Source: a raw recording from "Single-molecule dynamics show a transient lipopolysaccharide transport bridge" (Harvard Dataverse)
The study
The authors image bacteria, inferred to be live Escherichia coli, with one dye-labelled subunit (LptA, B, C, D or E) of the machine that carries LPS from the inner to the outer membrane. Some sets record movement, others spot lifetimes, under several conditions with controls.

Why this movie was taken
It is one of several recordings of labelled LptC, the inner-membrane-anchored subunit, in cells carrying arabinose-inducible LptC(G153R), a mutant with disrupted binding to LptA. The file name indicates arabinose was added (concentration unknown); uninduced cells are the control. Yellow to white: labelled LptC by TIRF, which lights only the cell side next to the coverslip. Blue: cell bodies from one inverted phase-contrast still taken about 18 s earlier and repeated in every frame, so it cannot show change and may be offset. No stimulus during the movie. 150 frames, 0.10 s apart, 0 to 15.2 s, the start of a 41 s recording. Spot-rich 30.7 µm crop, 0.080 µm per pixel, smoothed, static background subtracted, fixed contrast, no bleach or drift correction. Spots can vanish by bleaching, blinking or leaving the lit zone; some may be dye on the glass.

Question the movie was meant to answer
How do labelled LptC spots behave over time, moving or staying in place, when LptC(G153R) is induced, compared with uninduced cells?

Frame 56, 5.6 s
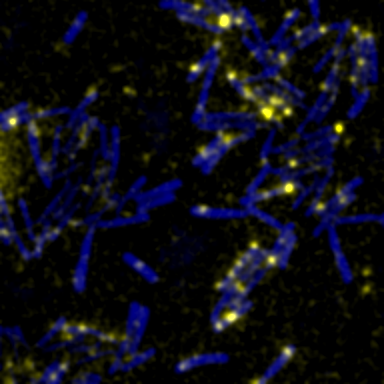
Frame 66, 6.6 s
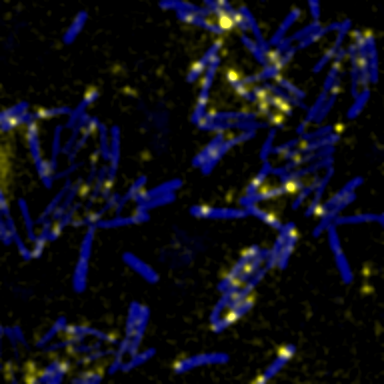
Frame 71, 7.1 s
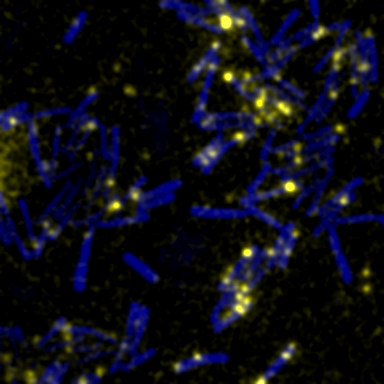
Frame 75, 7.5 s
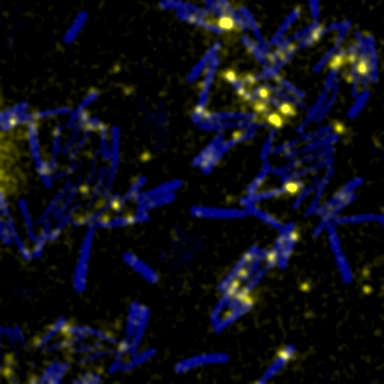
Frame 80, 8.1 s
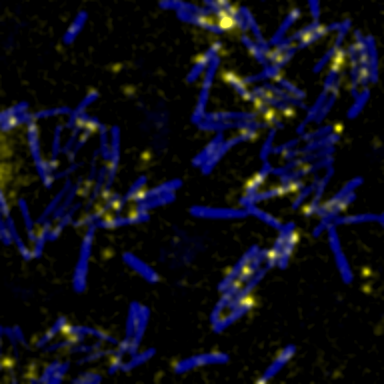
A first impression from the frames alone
One LptC focus appears to travel along a sparsely lit rod while a neighbouring focus stays in place. Seen: between 6.0 and 7.3 s the stack shows two main foci. One lies steadily farther along the rods' tilt at 6.0, 6.4, 6.6, 6.9, 7.1 and 7.3 s, by roughly 1.6 um in total. The other, about 1 um away, stays within roughly 0.3 um. Established: a free single-helix inner-membrane protein at 0.05 to 0.4 um2/s could cover such steps, whereas bridged LptC should not. Inference: this may be the cleanest view here of mobile and held LptC side by side, because few other spots are available to swap identity. A steady direction over a few steps is compatible with chance, so active transport is not implied. The notes do not describe this pair.

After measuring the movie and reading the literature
One protein spot glides, its neighbour hovers briefly
In one packed group of bacteria a labelled LptC spot slid about 1.4 micrometres along a cell in 1.3 seconds (perhaps 2 in total) while a spot on the neighbouring cell hovered for 0.8 seconds, but similar straight runs occur with and without the mutant protein and random diffusion can account for them.

LptC is anchored in the inner membrane. If free it should wander; if tied through LptA to the outer membrane it should stay put. The first reader picked one pair of foci in a dark stack of cells as a clean view of both.

The moving focus is real. A linker that refuses ambiguous matches follows it unbroken over frames 58-73. Its secure part, frames 58-71, covers 1.42 um; the whole track covers 1.97 um. The last frames are doubtful: two-spot fits split it at frames 72-73, and another focus stood nearby until frame 71. Its path stays within 0.28 um of one rod's axis through frame 73. Drift and stuck dye are excluded.

The staying focus is only half as described. It hovers within 0.23 um during eight frames (66-73), but its site is almost empty at frames 61-64, so the spot at 6.0 s and the one from 6.6 s cannot be called one molecule. It lies on the neighbouring rod. Adding frame 74 takes it past my own cut for "held". Eight frames fit slow diffusion near 0.02 um2/s (inference); a bridge is untested.

Is the straight run special? Alone, yes: about 1 to 3 in a thousand by matched diffusion, but it was chosen by eye. Among 589 tracks in six movies, 14 straight runs of 1 um were seen and 16.0 expected. A per-track test over 484 tracks gives 2 at p<=0.005 with 2.4 expected at the localisation error closest to that measured, but 7 if the error is set at 0.05 um. That sensitivity counts against a flat denial of directed motion. Injected directed tracks are detected in 65% of cases at that level, so common directed motion is unlikely while a few such tracks could hide. Straight runs occur in both uninduced controls (5 of 117 tracks) and in three of four induced movies (9 of 472), so they are not specific to the mutant.

Processing limits: smoothing, 2x enlargement and 100 ms exposures can merge neighbours or stretch one spot, and could have joined two spots at the end of the path; static background subtraction cannot create a moving focus. Cropping and selection by eye favour a striking path.

The source paper could not be opened; its title and record place moving and staying LptC within its question. The nearest paper opened tracks TonB and FepA. What remains is one ordinary example: a diffusing LptC spot beside a briefly slow one.

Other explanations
1. Spot swap in the mover's last frames (f72-74): about 25%. For: two-lobed fits at f72-73, a nearby focus until f71, fading. It would cut the run to 1.42 um, not abolish it. A swap within f58-71: about 7%; f69 is two-lobed, but blur of one fast step explains that and the linker saw no close rival.
2. Directed transport: about 5%. For: p 0.001-0.003 alone; an excess of straight tracks if the error is 0.05 um. Against: no excess at 0.03 um, none in the run counts, little step correlation.
3. Debris, free dye or flow outside the cell: about 5%. Against: parallel to one rod; runs elsewhere point in many directions. Its 0.16-0.28 um offset from the axis leaves it open.
4. Stage drift: excluded.
5. Held focus is two molecules in turn (f56-60, f66-74) rather than one blinking: about 60/40, judgement; the f61-64 gap cannot be resolved.
6. Held focus is bridge-bound: untested; 0.8 s is too short.
The percentages overlap (a tail swap is compatible with the best explanation).

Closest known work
Nearest paper opened: PMC5147803 (keyword passages), single-molecule tracking of TonB (inner membrane) and FepA in live E. coli, with simulations including exposure blur. Same: diffusion and confinement of envelope proteins. Differs: other proteins; confinement, not long straight runs. Left as new: only this individual LptC example.
PMC10842706 (source paper, could not be opened): same protein, data and question by title and record; content unverified.
PMC12498426 (opened by keyword): in vitro LptC dynamics, calls bridge interactions transient and cites the source paper; no live-cell tracking in the passages read.
PMC13742822 (opened, 1,786 characters only, no match): Lpt structure preprint.
PMC13056362 (not opened, listing only): aTrack, which classifies Brownian, confined and directed tracks.

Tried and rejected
Non-overlapping 14-frame windows with a 1.5 um cut missed the mover itself, so that zero was discarded; sliding 10-frame windows recover it. The 2D simulation in a check gave lower probabilities for the mover (P(net) 0.001-0.0275 over D 0.1-0.3 um2/s; P(z) about 0.002; at most 0.0004 when also matched on total step size); replaced by along-axis matching because cell width limits 2D steps, but it counts against chance. First fixed-spot control used wrong coordinates; redone in a check. An apparent slow rightward drift of the held focus over f55-127 in the kymograph has gaps and simultaneous spots, so no migration is claimed. Early-track fractions with radius of gyration below 0.12 um were 27-34% induced (4 movies) and 36% in both uninduced movies: in the direction of more held LptC without mutant, but small, with a linker biased to slow spots and two controls, so no mutant effect is claimed.

